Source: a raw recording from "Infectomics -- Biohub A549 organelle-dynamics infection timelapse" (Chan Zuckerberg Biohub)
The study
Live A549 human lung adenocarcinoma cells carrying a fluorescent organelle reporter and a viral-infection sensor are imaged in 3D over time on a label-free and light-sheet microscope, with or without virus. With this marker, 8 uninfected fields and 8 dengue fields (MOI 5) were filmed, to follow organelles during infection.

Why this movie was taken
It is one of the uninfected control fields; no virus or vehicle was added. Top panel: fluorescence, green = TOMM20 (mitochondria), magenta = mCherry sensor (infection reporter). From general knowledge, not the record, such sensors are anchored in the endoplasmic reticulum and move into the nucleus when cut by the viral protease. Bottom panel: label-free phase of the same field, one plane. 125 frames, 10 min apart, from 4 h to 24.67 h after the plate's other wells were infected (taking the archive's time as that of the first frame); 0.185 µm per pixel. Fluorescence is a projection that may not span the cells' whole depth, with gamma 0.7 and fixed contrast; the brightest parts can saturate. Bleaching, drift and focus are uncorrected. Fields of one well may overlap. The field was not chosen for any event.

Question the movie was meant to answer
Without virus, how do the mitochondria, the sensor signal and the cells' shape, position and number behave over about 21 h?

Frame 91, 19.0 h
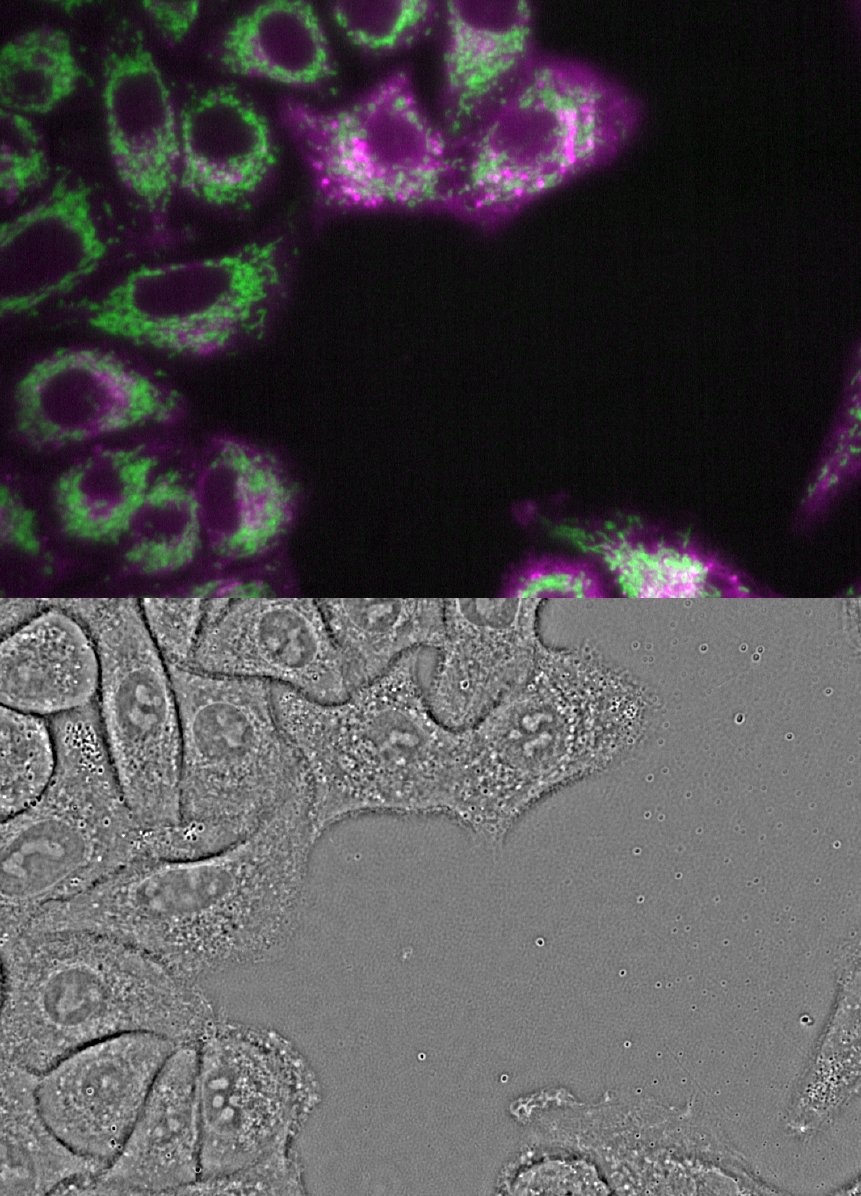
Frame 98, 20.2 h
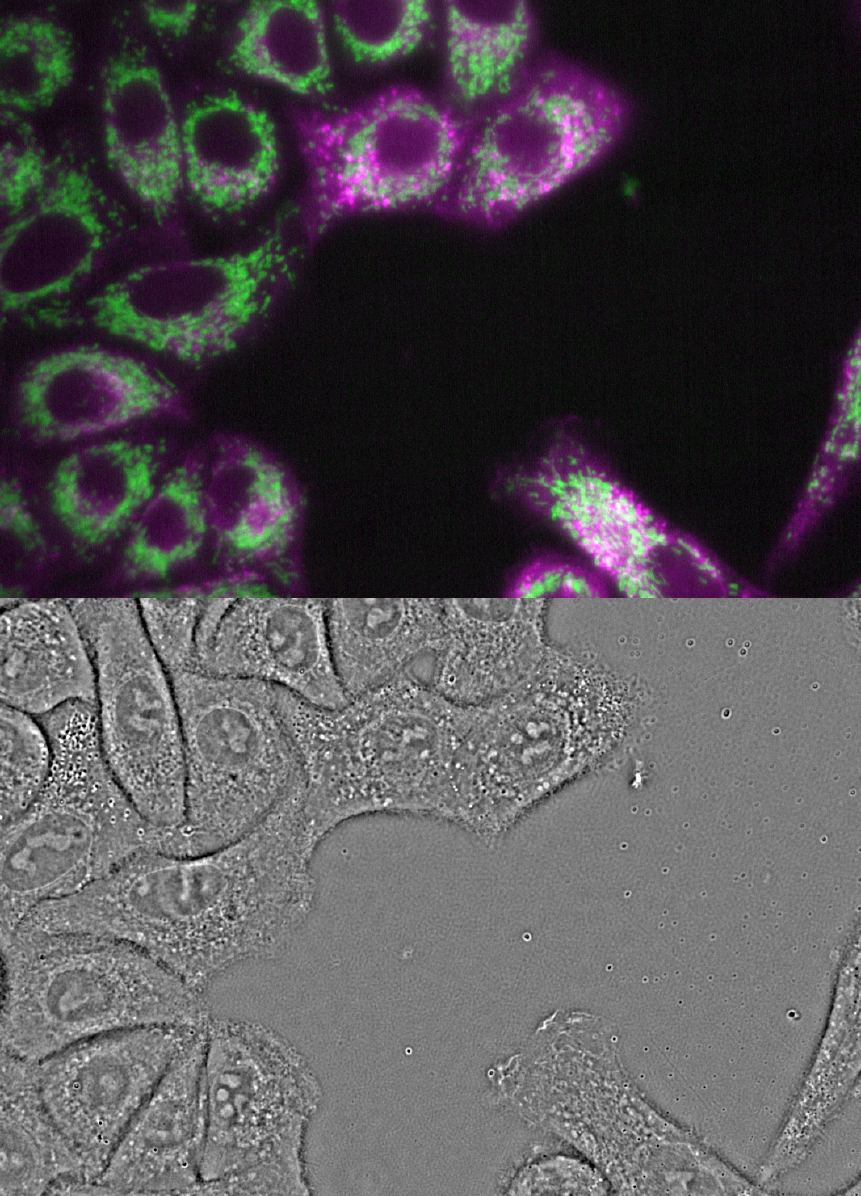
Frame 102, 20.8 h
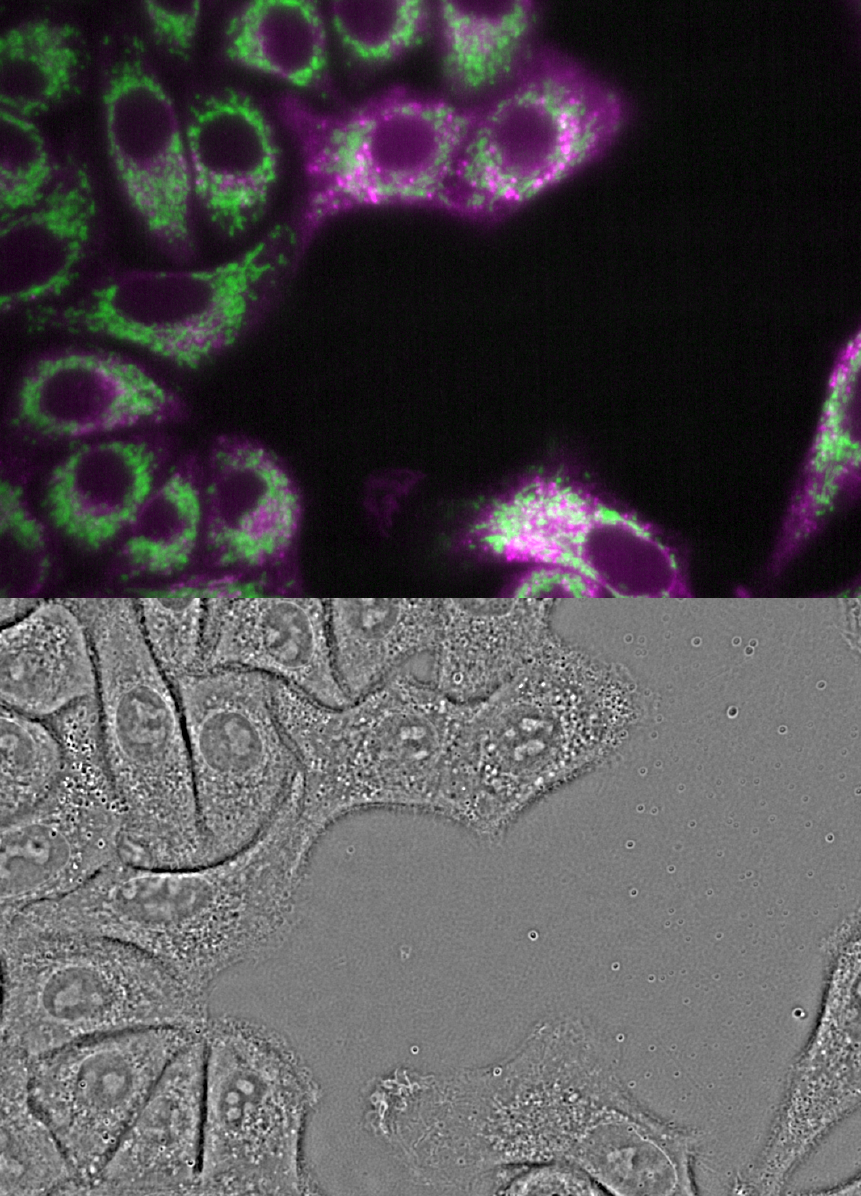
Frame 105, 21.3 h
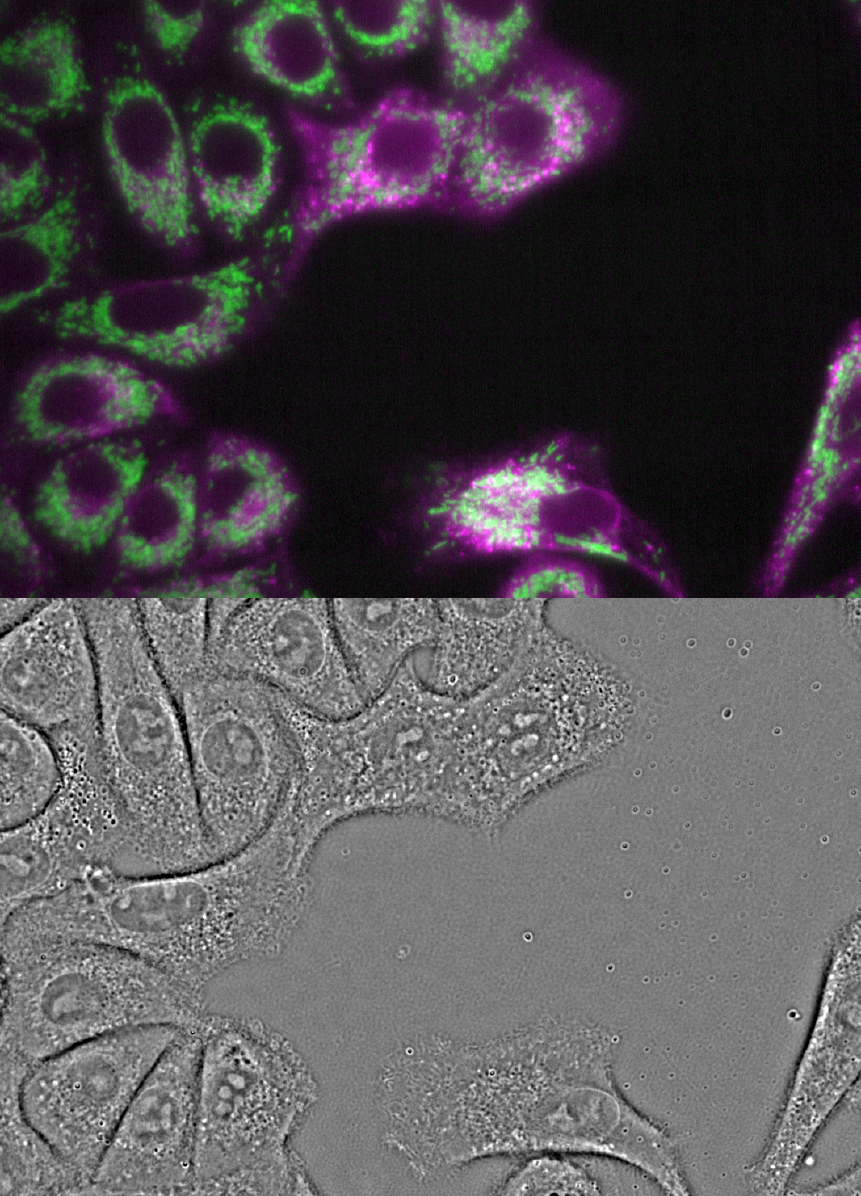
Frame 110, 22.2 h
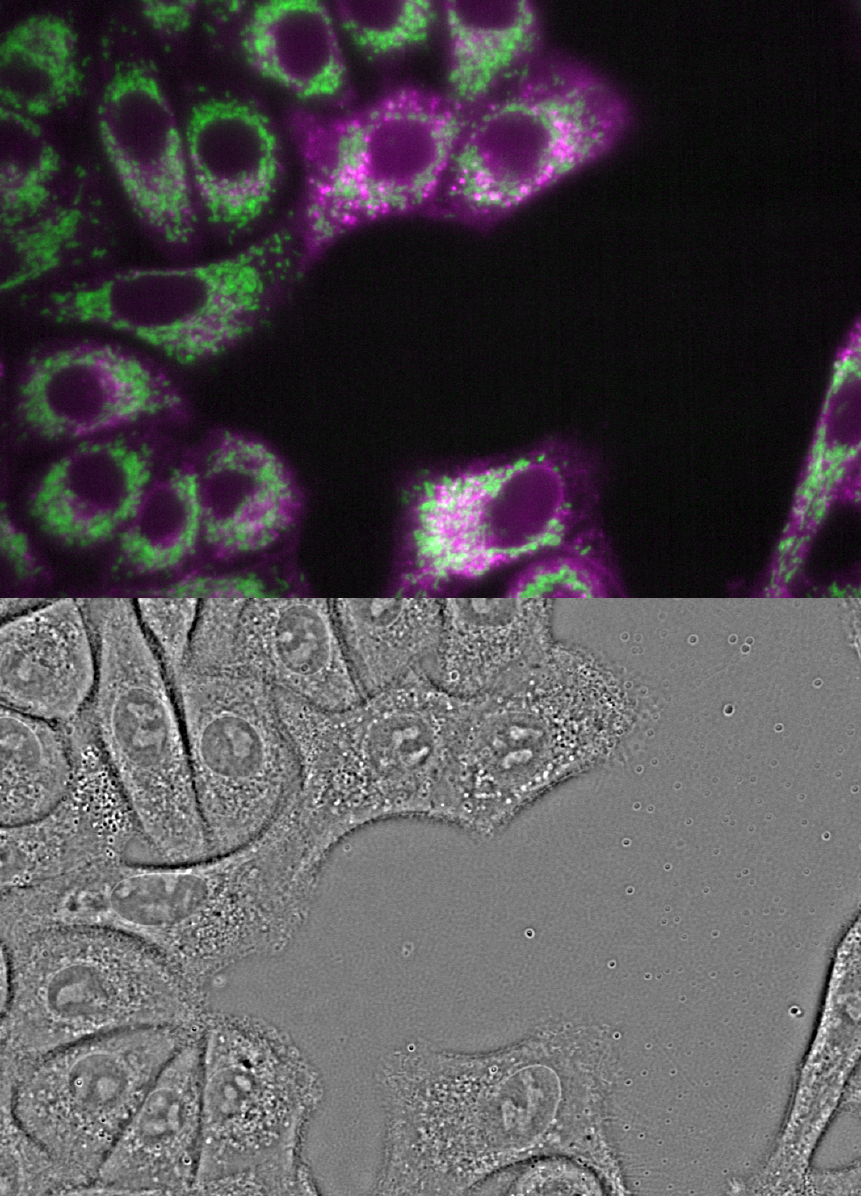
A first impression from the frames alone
Sensor marks thin, mitochondria-free ruffles as detached-looking crescents, hinting at a pool that is not reticulum-bound. In the frames, a faint sensor crescent appears in the ruffle at 18.7, 19.3, 20.5-21.0 and 22.8 h, with almost no signal between it and the cell body although phase shows continuous lamella. The pair's ruffles and thin strand look similar at 4.0-5.7 h. From established knowledge, reticulum usually thins out toward lamellipodia, whereas a cytosolic or plasma-membrane probe brightens wherever a sheet folds or thickens. I infer that some sensor may be soluble or at the plasma membrane without any virus. The background's anchoring of the sensor is itself general knowledge, so this pool could set the nuclear floor for infection scoring. Early reticulum entry into ruffles is the alternative.

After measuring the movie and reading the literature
Infection sensor also lights mitochondria-free ruffles in uninfected cells
In uninfected cells, faint signal from a red infection sensor also shows in the folded ruffles at the cell's edge, where there are no mitochondria, but the movies cannot tell whether that sensor is loose, on the outer membrane or on fine strands of reticulum.

The test that would settle the reader's interpretation, a reticulum marker, FRAP or the raw 3D stack in the same ruffles, cannot be run here. What can be checked is the observation, and it holds.

A crawling uninfected A549 cell throws up folded ruffles that carry faint sensor signal. In 10 of 10 ruffles outlined from phase within hand-drawn boxes, linearised red averaged 39-57 above a background of 12-17, with TOMM20 at zero. In 7 of 8 profiles red dips to 9-19 between crescent and body; the eighth, frame 91, shows no clear dip. Phase shows continuous lamella there, so the crescents are attached and the gap is dim sheet. An automated detector finds red above +6 in 37 of 41 large events, but in only 61% of all 146.

The red depends on the sensor. In sensor-free well B1, ruffles plain in phase are dark in red: 0 of 6 large events, all from one gap in the sheet. Three of 3 sensor-bearing movies opened show it, two of them from the main movie's own well and the dengue one early in its course. Events are repeated frames of few cells.

Which compartment holds this sensor is open. A soluble or plasma-membrane protein would brighten where a sheet folds; a membrane-bound mCherry probe marks ruffles in light-sheet work (PMC8042924). Reticulum tubules can also grow toward convex crawling edges (PMC12527913). Fine texture matching was inconsistent. The projection itself makes stacked folds bright and thin sheet dim, so crescents need no enrichment. I lean to a non-reticulum pool, 55 to 40, as inference.

In the dengue movie, ruffle signal falls as nuclei fill: unselected medians +13.6, +6.7, +1.3 and 0.0, rising to +6.8 late with bright debris; hand-kept ruffles +18, +8, +5 (n=19, 11, 5). The picking was not blind, cells were not tracked, and it is one field. Main-movie ruffles stay bright late (+41, n=12), so bleaching alone is unlikely, although frames 31-60 are weaker (+12, n=8). Fading suggests mostly uncut sensor, or sensor that can enter the nucleus, but a reticulum, cytosolic or membrane pool would all fade.

The claim that this pool sets the nuclear floor is untested. The migrating cell's nucleus reads about 170, but the projection may include reticulum above and below it, and a nucleolar-exclusion test failed its positive control.

The record does not mention this. The nearest sensor paper opened, PMC9640912, shares the design class and shows nuclear entry on cleavage; what is left as new is only the ruffle signal in uninfected cells. It is a real but modest reporter caveat.

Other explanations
1. Reticulum tubules enter the ruffles, about 40%. For: the presumed anchoring; tubules grow toward convex migrating edges (PMC12527913); blurred sparse tubules could give both the dim lamella and the brighter folds. Against: nothing decisive; no network texture is resolved, but resolution may not allow it. 
2. Plasma membrane versus soluble: not separable here. A published sensor uses the transferrin receptor's transmembrane domain (PMC9640912); whether this one does is unknown, and surface leak is my inference. 
3. Already-cut inert mCherry: mildly disfavoured by the dengue fading, which is not blind. 
4. Autofluorescence, scatter, crosstalk or display scaling as the source of the red: under 5%. 
5. Projection: it can produce the crescent shape. Stacked folds brighten without any enrichment, and the display range makes dim lamella look empty. It cannot produce red where no sensor is present. 
6. Detached debris: rejected for the migrating cell, whose phase shows attached lamella.

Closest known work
Nearest opened: PMC9640912 (passages), FlavER, a dengue sensor with cytoplasmic fluorescent protein and NLS anchored in the reticulum by the transferrin receptor transmembrane domain with a lumenal KDEL protein. Same: design class, nuclear entry on cleavage. Differs: may not be this construct; no ruffle signal in the passages read. Left as new: only that a sensor of this class is visible in uninfected ruffles. PMC12527913 (opened, passages): reticulum tubules grow in the direction of migration at convex edges of MDCK gaps; supports the rival; no sensor, and no ruffle crescents in passages read. PMC8042924 (opened, passages): light-sheet ruffles, mean thickness 0.83 µm, marked by membrane-localised mCherry PA-Rac1; same in that a membrane probe is bright in ruffles, differs in being Rac1 itself. PMC11203561 (search listing only): reticulum-to-nucleus coronavirus protease sensor.

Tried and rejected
Nucleolar imprint as a test for soluble nuclear sensor: uninformative, since the positive control (dengue nuclei after translocation: ratio 1.02, correlation 0.20) shows no exclusion; migrating cell 1.03, 0.14. Fine phase-to-red texture matching in crescents: inconsistent. First automatic ruffle masks took in the nucleus and a neighbouring cell's rim, so their 3.5-fold ruffle/lamella ratio was discarded. Automatic dengue events include floating round cells and late debris; re-picked by eye, not blind. Ruffle brightness was not compared with nuclear brightness cell by cell.

